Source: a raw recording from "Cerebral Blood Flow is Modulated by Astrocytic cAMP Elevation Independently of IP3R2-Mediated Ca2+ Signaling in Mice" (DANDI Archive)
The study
Astrocytes wrap the brain's blood vessels. The authors ask whether raising astrocyte cAMP changes vessel diameter, and whether this needs calcium release through IP3R2. In test mice, astrocytes express bPAC, a bacterial enzyme that makes cAMP under blue light.

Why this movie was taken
It is one of many recordings, from the control group compared with bPAC mice. Female, 12 weeks, ketamine-xylazine anaesthesia; the file's strain field names an Itpr2 (IP3R2) mutant line, but the caption says only control. Somatosensory cortex is seen from above by one-photon macroscope. Albumin-mScarlet labels plasma, so surface vessels are bright. Left: fluorescence. Right: smoothed change from the first 18 s, -5% (black) to +5% (white); bright lines along both walls mean widening, dark lines narrowing, one of each movement. The clip runs 0 to 119.2 s, 150 frames, about 0.8 s apart (four raw frames averaged), excerpted from a longer recording. Blue light: 18.9 to 19.9 s; its camera leak can dim all vessels then. Sideways shifts and broad brightness changes were corrected; bleaching background may still slowly brighten vessels. Scale not recorded; vessel types are not labelled.

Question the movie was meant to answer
Without bPAC, does vessel diameter change around or after the blue-light pulse, and if so, where and when?

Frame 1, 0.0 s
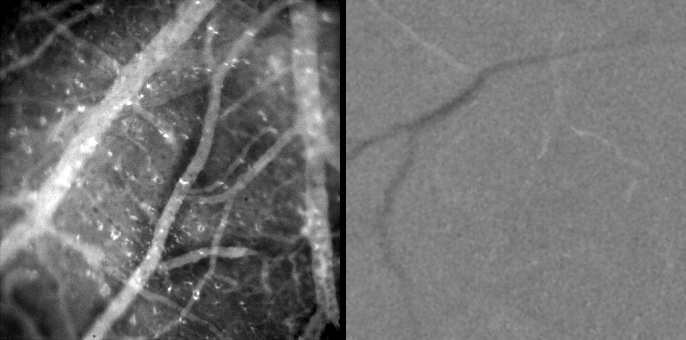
This is the surface circulation of somatosensory cortex, its plasma filled with albumin-mScarlet, so each fluorescent band is the lumen of a pial vessel or its branch. Arteries set their calibre through smooth muscle tone and feed penetrating arterioles; veins drain the tissue and change diameter more passively. The two broadest trunks are probably veins. The central trunk is only about half as wide, has sharper edges and tapers along its length, so it could be an artery, but nothing labels vessel type. From other work, astrocyte endfeet enclose vessels within the cortex and can release vasoactive signals. This control animal should lack bPAC, so the coming blue pulse should not generate astrocyte cAMP; it tests for responses to light or handling and for spontaneous vasomotion.

The pulse is still almost 19 s away, and the trunks sit near their baseline-average calibre, since the change map is nearly flat along them. One branching path differs: it is darker than its own baseline average and crosses the course of the trunks, with no equally prominent lumen in the fluorescence view. It is probably an out-of-focus meningeal vessel. It is dim across its whole width, without separate wall lines, so less labelled plasma or a focus change is as likely as narrowing. A few fine branches are slightly brighter.

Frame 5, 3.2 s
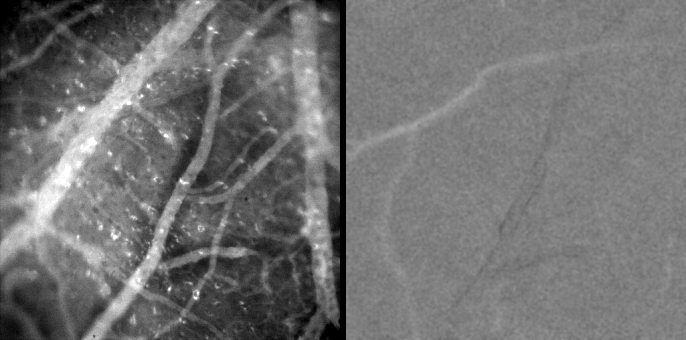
The central trunk narrows slightly and spontaneously, about 16 s before the blue light. By 3.2 s thin dark lines run along both of its walls and its lower side branch darkens too, which is the sign of narrowing. Its width is about 0.8% below the baseline average, and the branch falls by a similar amount. The change builds over 2 to 3 s, the pace of smooth muscle, and two connected vessels share it. The trunk is therefore probably a pial artery showing vasomotion, although streams richer in red cells could darken parts of a lumen. The two broad trunks keep their calibre.

The crossing meningeal path behaves differently. It is still faintly dark at 2.4 s and bright along its whole length and side branch by 3.2 s. That step takes under a second, quick for slow vasomotion, and the whole width brightens without separate wall lines. Heartbeat or breathing, sampled too slowly to follow, could be pulsing the vessel, or its plasma-to-red-cell ratio may be changing; widening is possible but unproven.

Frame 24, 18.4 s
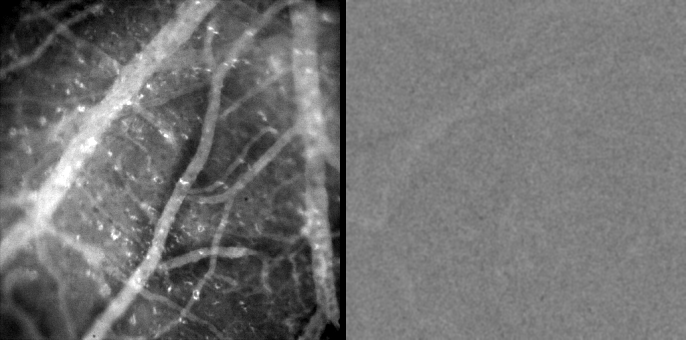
The central trunk goes through a full spontaneous cycle of vasomotion before the blue pulse. From 5.6 to 8.0 s bright lines run along both walls of the trunk, along both walls of its lower side branch and along fine twigs leaving it. The trunk peaks about 1.6% above its baseline width and the branch about 3% near 6.4 s. Dark wall lines then replace them, with the trunk about 0.9% and the branch about 1.7% narrower near 15 s, and both are back at baseline by 18.4 s. Such a slow, shared swing fits smooth muscle in an arterial tree; in awake mice vasomotion is likewise strongest in arterial walls and weakest in veins (PMC12361817). The two broad trunks stay within about 0.3%, as expected of veins.

The crossing meningeal path fluctuates faster and out of step: dark at 8.0 and 13.6 s, bright at 16.0 s and only faintly bright now. At 11.2 s a hooked side segment is bright while the main path is faintly dark, which argues against a heartbeat pulse alone. Passing blood with more or less labelled plasma is probably involved. Any response to light must outlast or exceed these swings.

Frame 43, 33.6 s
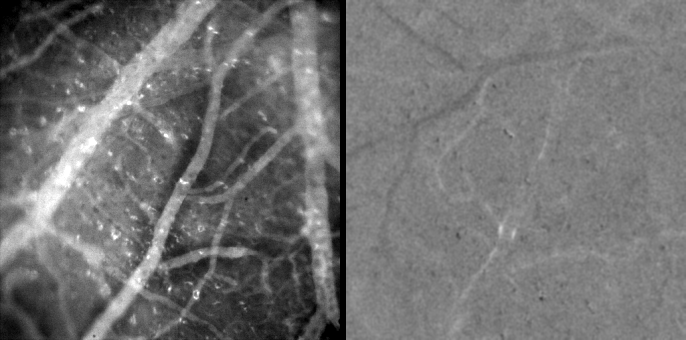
The central trunk widens again, beginning several seconds after the blue pulse. The uniform dimming of lumens at 19.2 s is light leak. The trunk then stays at baseline width until about 25 s, rises to about 1.6% above it by 28.8 s and is still near 1.7% at 33.6 s. Bright lines along both walls at 28.8 s, and similar lines along its lower side branch, which widens about 2%, mark real dilation. By 33.6 s a thin side branch is brighter and both trunk walls are intense beside its junction; a dilating arteriole too fine to show two walls would look like this. The peak matches the spontaneous swing near 6.4 s but already lasts longer. Without bPAC a cAMP-driven response is not expected, and one late widening cannot separate an effect of light or arousal from the next cycle of vasomotion.

The crossing meningeal path keeps its faster fluctuations: dark at 20.8 s, bright at 23.2 s, faintly dark at 25.6 s, bright at 28.8 s and dark again now. At 23.2 s one thin branch is dark while the path it joins is bright, which favours uneven plasma and red-cell content over a shared pressure pulse.

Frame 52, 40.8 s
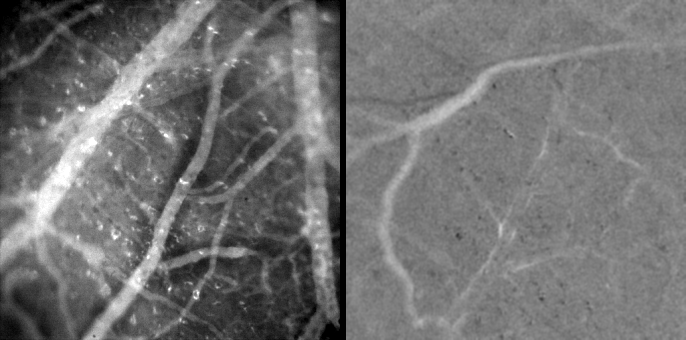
The central artery stays dilated, with one partial relaxation. Its width peaks near 1.9% above baseline at about 35 to 36 s, eases to 0.8% at 38.4 s and returns to about 1.8% by 40.8 s. Its lower side branch relaxes almost to baseline and rewidens less, to about 1%. The wall lines fade and return with these changes. This dip and recovery within about 5 s is the pace of smooth muscle tone; it began after light, but its size is no more than slightly above the swing before it.

The crossing meningeal path changes mainly in content. At 35.2 s its hooked side branch and a thin curved branch brighten while the main path is dark. By 38.4 s the main path is near baseline, and then it and its long descending branch brighten across their full width, strongly by 40.8 s. At 40.0 s a thin dark branch meets the brightening path, so neighbouring segments disagree.

Plasma skimming, where branches receive different shares of red cells, would explain this better than one shared pressure pulse; some widening of the path remains possible. Its weak lumen in the fluorescence view, despite large swings, fits an out-of-focus meningeal vessel.

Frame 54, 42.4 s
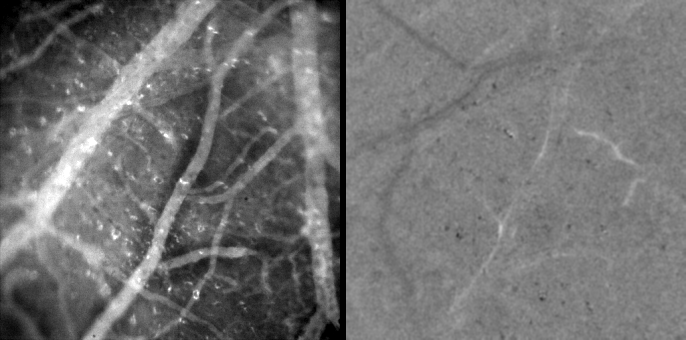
The crossing meningeal path and its long descending branch reverse within 1.6 s: strongly bright at 40.8 s, clearly weaker at 41.6 s, and slightly darker than baseline by 42.4 s. Such a quick, whole-length reversal is probably a plasma-rich stretch of blood being replaced by blood with more red cells, since smooth muscle usually changes tone more slowly. At 41.6 s the middle seems to fade before the edges, and the dark core is then narrower than the earlier bright band. Faster flow along the axis could do this, though residual widening could also leave bright edges.

A separate straight branch joining the path darkens too, while thin vessels on the far side of the central trunk stay bright or brighten. These vessels therefore do not share one pressure change.

The central artery does not follow the reversal. It remains about 1.8% wider than baseline, while its lower side branch relaxes from about 1% to 0.5%. The wall line is now stronger on one side, probably because slight tissue shift adds to the widening. About 22 s after the light the dilation persists, within the range that slow vasomotion can produce.

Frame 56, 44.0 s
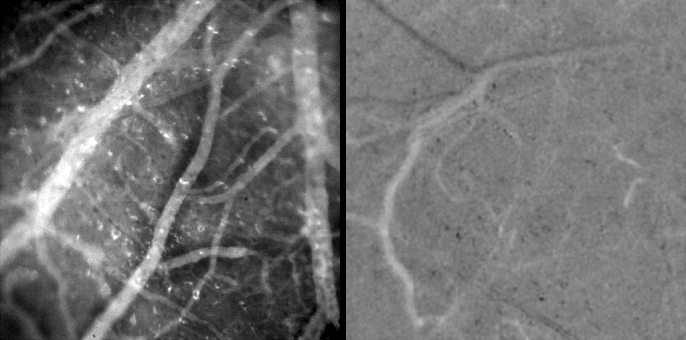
The crossing meningeal path seems to collect blood from branches with different plasma content, so it is more likely a vein than an artery. Its long descending branch returns to baseline first, by 43.2 s, while the main path is still dark. By 44.0 s that branch is strongly bright across its width, as are short side branches and a thin curved one, while the straight branch joining higher up stays dark. Beyond their junction, a dark stream runs beside a bright one, as if plasma-rich and red-cell-rich blood had merged without mixing. A small sideways shift can also pair dark with bright, but would not explain the opposite, full-width signals in the two branches.

Brightening within about 0.8 s is fast for smooth muscle, so altered blood content remains the better explanation, although some widening is possible. The central artery is meanwhile steady, about 1.6% wider than baseline, although its wall lines look fainter. About 24 s after the light it is still dilated, but less than 2%, so this remains hard to tell from slow spontaneous tone.

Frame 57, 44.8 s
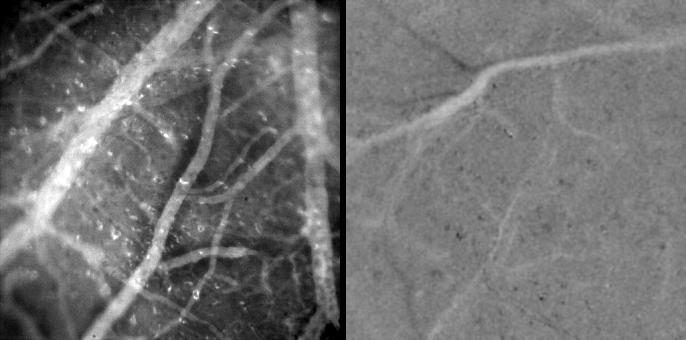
Blood in the probable meningeal vein appears to be moving as a labelled-plasma-rich stretch from its long descending branch into the main path. That branch, bright across its width at 44.0 s, falls almost to baseline by 44.8 s. Its far end is already slightly dark while traces of brightness remain nearer the junction. The main path's brightness now reaches the far edge of the view. This order fits flow from branch to main path, strengthening the vein reading, though 0.8 s sampling cannot prove direction.

A tributary that was faint at 44.0 s also brightens into the main path, while the straight branch stays dark but weakens. Neighbouring branches thus deliver different blood in turn, which a shared pressure pulse or light-driven dilation would not readily explain.

The central artery remains about 1.5% wider than baseline, with a bright line along one wall and a faint partner opposite. It does not jump with the meningeal vein, so the two vessels are changing by separate processes: slow wall tone in one and changing blood content in the other.

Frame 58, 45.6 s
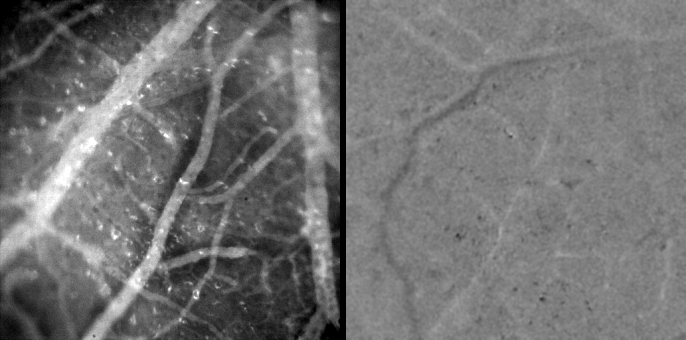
A red-cell-rich stretch of blood has probably followed the plasma-rich one through the suspected meningeal vein. At 44.8 s only the far end of the long descending branch was slightly dark. By 45.6 s the whole branch is dark, and the darkness continues into the main path, weakening toward the far edge of the view. This order again fits flow from branch to main path.

The straight branch has meanwhile switched from dark to faintly bright. Beyond its junction, a pale stream lies on the side where it enters, beside the dark one. At 44.0 s the two streams had the opposite contents, so the pattern follows whatever each branch delivers. That supports merging without mixing. The dark band is narrower than the earlier bright one, but it probably marks one stream within the lumen rather than a narrowed vessel.

The central artery is beginning to relax. Its width has eased from about 1.5% to 1.2% above baseline and its lower side branch is almost back to baseline, so the wall lines weaken. Nearly 26 s after the light, the widening seen since about 27 s is fading rather than holding.

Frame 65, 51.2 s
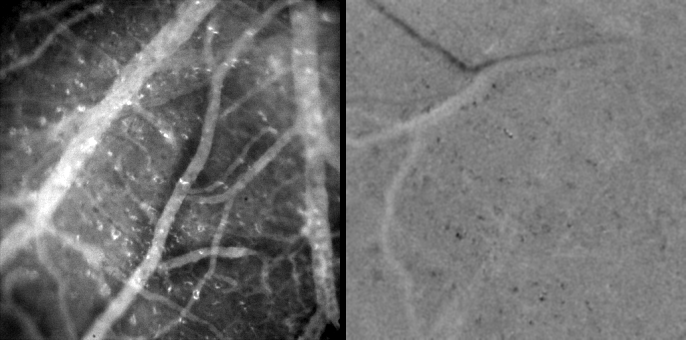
The central artery has relaxed almost to its baseline width. It falls from about 1.2% above baseline at 45.6 s to about 0.4% by 51.2 s, its lower side branch is back at baseline, and the wall lines are nearly gone. The widening that began after the pulse therefore lasted roughly 20 s and reversed without further light, as a slow cycle of vasomotion would.

The probable meningeal vein is again collecting blood of different content from three feeders, and the streams stay separate where they merge. The red-cell-rich stretch clears by 47.2 s, and weak bright and dark phases follow. At 50.4 s the side tributary nearest the edge of the view sends a thin bright stream along its own side of the main path, beside a faintly dark one. By 51.2 s this tributary, the long descending branch and the main path are all bright, while the straight branch has turned strongly dark. Beyond its junction, a dark stream hugs its side of the vein beside the bright one, repeating the 44.0 s arrangement. Laminar flow with little mixing would produce this; wall movement would not readily darken one feeder while brightening the others.

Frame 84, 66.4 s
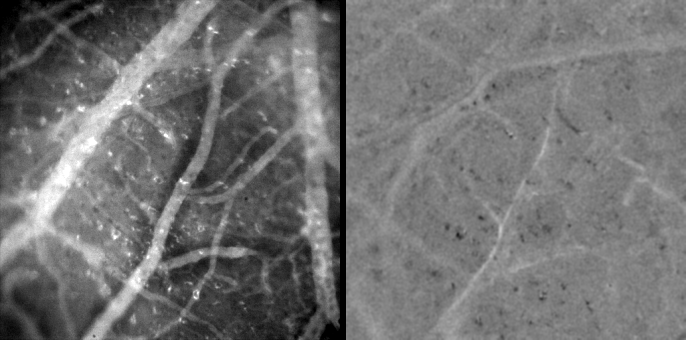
The central artery makes its quickest swing so far, constricting and then dilating with no new stimulus. After a small rise to about 1.3% near 58 s it narrows to about 0.5% below baseline at 61.6 s, when dark lines mark a wall of the trunk and its lower side branch, which is 1.6% narrower. By 66.4 s both have widened to about 2% above baseline. Both walls brighten, one more than the other, probably because a slight shift adds to the widening. Two connected vessels changing together over 4 to 5 s fits spontaneous arterial vasomotion, more than 40 s after the light. It reaches at least the size of the widening that followed the pulse, so that earlier event needs no effect of light.

The probable meningeal vein keeps receiving blood of changing content. Its long descending branch and main path are bright at 54.4 and again from 56.8 to 58.4 s. The straight branch's red-cell-rich blood has cleared by 59.2 s. A thin dark stream remains beyond the junction at 61.6 s, then branch and main path brighten together around 63 to 64 s and partly fade by 66.4 s.

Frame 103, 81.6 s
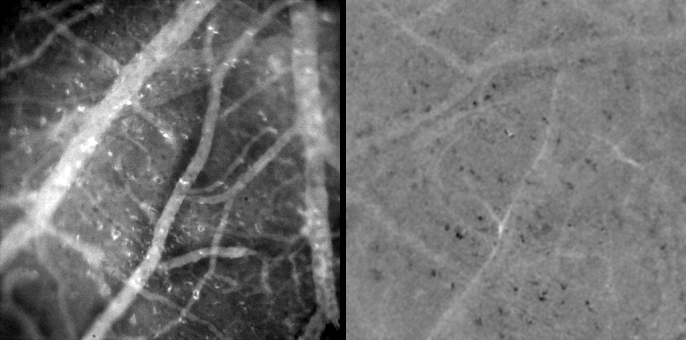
The central artery relaxes from its dilation and begins a smaller one. Its width peaks about 2.4% above baseline at 67.2 s, falls back to baseline by about 75 s and recovers to about 0.9% by 81.6 s. Its lower side branch falls about 1% below baseline at 75 s and recovers less. Bright wall lines break up and return with these changes. The slow decline, over about 8 s, again fits smooth muscle tone cycling about a minute after the light.

The probable meningeal vein keeps carrying alternating plasma-rich and red-cell-rich blood. The main path is bright at 68.8 s and brightens again at 76.8 s with the whole long descending branch. That branch's hooked far end now reaches the central trunk, and a short, bright segment appears beyond it, so this vessel probably passes over or under the artery as a separate circuit. At 77.6 s nearly all the feeders, including the hooked and curved ones, are bright together.

By 79.2 s the main path is dark while a thin pale line runs beside it, which cannot be a uniform wall response. At 81.6 s the straight branch is bright and a pale stream lies on its side beyond the junction, next to a darker one, again consistent with unmixed streams.

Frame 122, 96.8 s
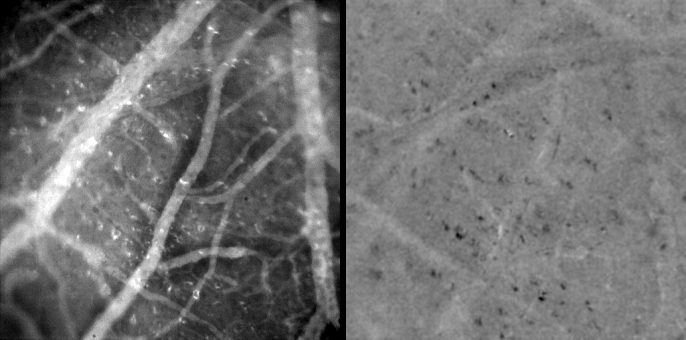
The central artery completes another spontaneous cycle. It widens together with its lower side branch to about 1.9% above baseline near 88 s, then both relax to within about 0.3% of baseline by 94 to 97 s. Only a short wall line near the fine side branch remains. About 77 s after the light, arterial tone is still rising and falling by a percent or two with no link to the pulse.

The probable meningeal vein is again fed in turn by branches carrying plasma-rich blood. By 89.6 s a straight feeder and the feeder reaching the edge of the view are both bright, and the main path is bright too. At 92.0 s the near part of the long descending branch is bright as well and the main path brightens further. By 94.4 s the edge feeder has faded but that part of the long branch stays bright, and by 96.8 s only pale lines remain beside a faintly dark core. Such staggered inflow fits changing blood content better than wall movement. A broad branch beside the left trunk stays faintly bright without wall lines, so slow background brightening is possible.

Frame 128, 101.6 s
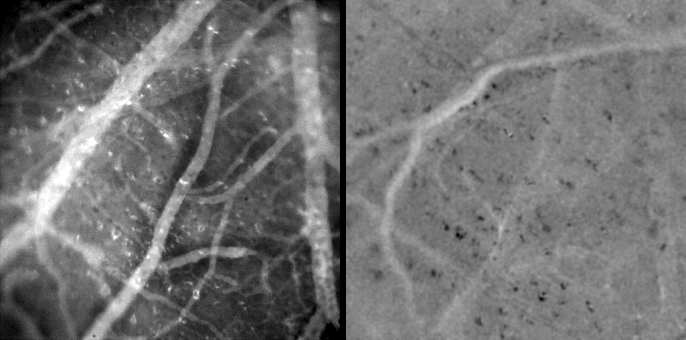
The suspected meningeal vein carries two plasma-rich stretches of blood in quick succession, and both appear to travel from the long descending branch into the main path. At 97.6 s the branch, its hooked far end and a short side feeder are bright, while the main path is only weakly bright and fades toward the edge of the view. By 98.4 s the branch has largely cleared and the main path is bright out to the edge. Darker, probably red-cell-rich blood follows at 99.2 s. The branch then brightens again at 100.8 s, and the main path by 101.6 s, now with some brightness in the feeder nearest the edge. This repeated order strengthens the flow direction proposed at 44.8 s, although undersampled breathing or pulse motion could mimic it. Widening would not readily pass along the vessel and clear this fast.

The central artery changes slowly instead, widening from about 0.2% to 1.0% above baseline over these 4 s without following the vein's swings. About 82 s after the light, this is the start of another small cycle of tone rather than a light response.

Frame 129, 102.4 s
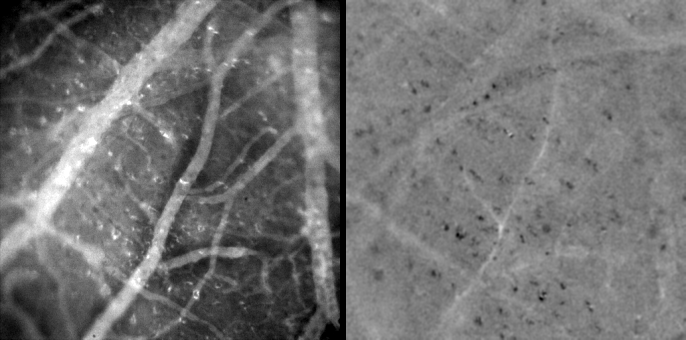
The suspected meningeal vein clears its second plasma-rich stretch within 0.8 s, while the central artery widens a little more. The long descending branch drops from bright across its width to about baseline. The main path falls from strongly bright to baseline, with a weak pale trace left at the far edge of the view. This fits brighter blood being flushed outward and replaced by blood with more red cells, as at 99.2 s, and is faster than smooth muscle would usually relax.

The central artery is now about 1.4% wider than baseline and its lower side branch about 1.3%. A bright line runs along one wall well above and below the junction with the fine side branch, which also brightens further along, with only a faint partner opposite. The shared widening fits smooth muscle relaxing in one arterial tree, with a slight shift making the walls unequal. The two vessels change in opposite directions and at different speeds, so wall tone in the artery does not drive the vein's signal. About 83 s after the light, the change resembles the earlier spontaneous swings.

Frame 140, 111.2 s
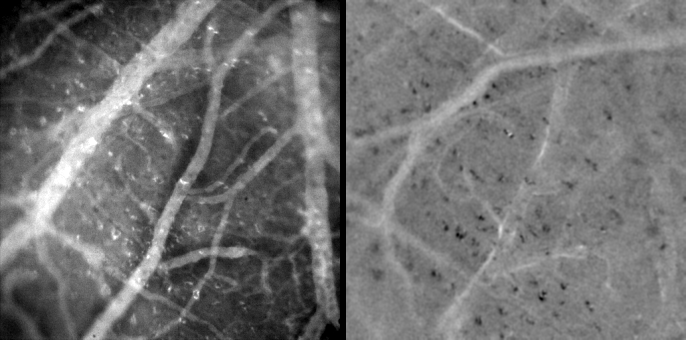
The central artery dilates to about its largest width so far. It eases to about 1.0% above baseline near 106 s, then widens to about 2.5% by 111.2 s, and its lower side branch goes from about 0.2% to 2.4%. Bright lines flank the trunk along both walls, and the fine side twigs brighten with it. The change takes about 4 s and involves the whole visible tree, so this is probably another spontaneous relaxation of arterial smooth muscle, about 91 s after the light. The peak is only slightly above the one near 67 s.

The suspected meningeal vein receives another plasma-rich stretch of blood, then a stronger one. The long descending branch and main path are bright at 107.2 and 108.0 s, while the straight branch turns dark at 108.0 s. By 109.6 s the main path has cleared and a second straight feeder, parallel to the first, is bright near its junction. At 111.2 s the main path, long branch, second straight feeder and edge feeder are all bright, while the first straight branch stays slightly dark. Unequal blood content explains the mismatch, although a breath-linked pressure change or focus shift could add to such widespread brightening.

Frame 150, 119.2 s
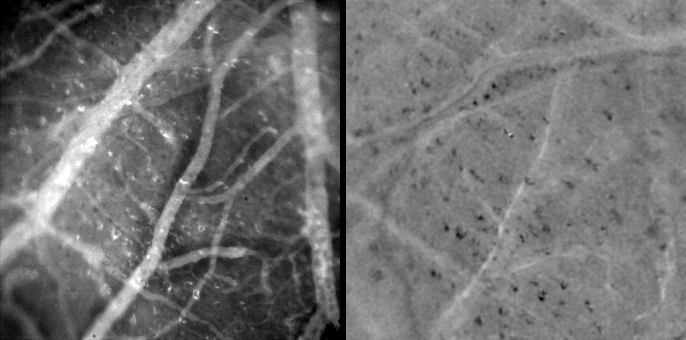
The central artery ends the clip dilated. It holds about 2.0 to 2.6% above baseline from 111 s to the end, dipping near 115 s, with its lower side branch 1.4 to 2.6% wider. The bright line is long and continuous but strongest along one wall, so a slight sideways drift, and slow brightening of the lumen, probably add to the widening. Similar swings occurred before the light and again around 67 and 88 s. This late level, 92 to 99 s after the pulse, therefore cannot be tied to it. The two broad trunks stay within about 1% of their baseline width.

The suspected meningeal vein still carries unmixed streams. It clears by 112.8 s, and its long descending branch and main path are bright again by 115.2 s. At 116.8 s two parallel straight feeders carry opposite contents, one dark and one bright. The dark one sends a dark stream along its side of the vein toward the edge of the view, beside the bright blood, which again supports flow in that direction. By 119.2 s a thin dark core lies between pale lines, probably red-cell-rich blood along the axis.

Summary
Pial vessels carry blood over the cortex; arteries set their calibre through smooth muscle, while veins change more passively. Albumin-mScarlet fills plasma but not red cells, so a vessel's brightness depends on blood content as well as width. Two kinds of change ran side by side here.

The central trunk, about half as wide as the two broadest trunks, is probably a pial artery. It widened and narrowed slowly together with its lower side branch, with bright or dark lines along both walls: about 1.6% above baseline near 6.4 s, 0.9% below near 15 s, up to 1.9% above from 27 to 45 s, 0.6% below at 62 s, then peaks near 67, 88 and 112 s. The two broadest trunks, probably veins, kept their width to within about 1%.

A dim path crossing them is probably an out-of-focus meningeal vein. Its brightness changed within 1 to 2 s, for example strongly bright at 40.8 s and dark at 45.6 s. Feeders often carried opposite contents, and paired dark and bright streams lay beyond their junctions (44.0, 51.2, 116.8 s), as if plasma-rich and red-cell-rich blood merged with little mixing. Bright stretches apparently travelled from the long branch into the main path (44.0–44.8, 97.6–98.4 s).

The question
Largely answered for this clip. Diameter does change without bPAC, in the central artery and its side branch, but not clearly because of the light. The artery was at baseline from 20 to 24 s, widened from about 25 s, stayed 1 to 2% wide for most of 27 to 45 s, and was back near baseline by 51 s. A spontaneous swing of nearly the same height (1.6%), though shorter, came before the light, and larger ones came at 67 and 112 s with no new stimulus. Another recording of the same mouse shows similar arterial swings of about 1% before and after its pulse, with no sustained dilation. In one bPAC mouse measured the same way, two vessel segments widened by about 2 to 5% within some 20 s of the light and stayed wide, so a response of that kind would have been visible here.

One trial cannot exclude a small, delayed effect of light at about 6 to 25 s. The late rise is partly mixed with slow drift. Vessel types are inferred, and the clip cannot test IP3R2.

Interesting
1. The central artery and its side branch dilate and constrict together under anaesthesia, while the broad veins do not. In awake mice vasomotion is also strongest in arterial walls and weakest in veins (PMC12361817). I am fairly confident; two-photon line scans across artery and vein, with many light and sham trials, would separate spontaneous tone from any effect of light.

2. Blood in the suspected meningeal vein appears to stay in separate streams, with feeders delivering different plasma fractions in turn. This could reflect uneven red-cell distribution upstream. I am moderately confident; breathing or pulse motion sampled every 0.8 s could contribute. Fast line scans with labelled red cells, plus respiration and ECG recordings, would test it.

3. Some small bright spots lying between and over vessels dim steadily, losing about 2% by the end, and so become dark specks in the change map. They may be perivascular or meningeal macrophages holding albumin that bleaches, whereas flowing plasma is replaced. The loss of signal is clear, though slight shift adds to it at some spots; cell identity is a guess. CD206 labelling and varied excitation power would test it.

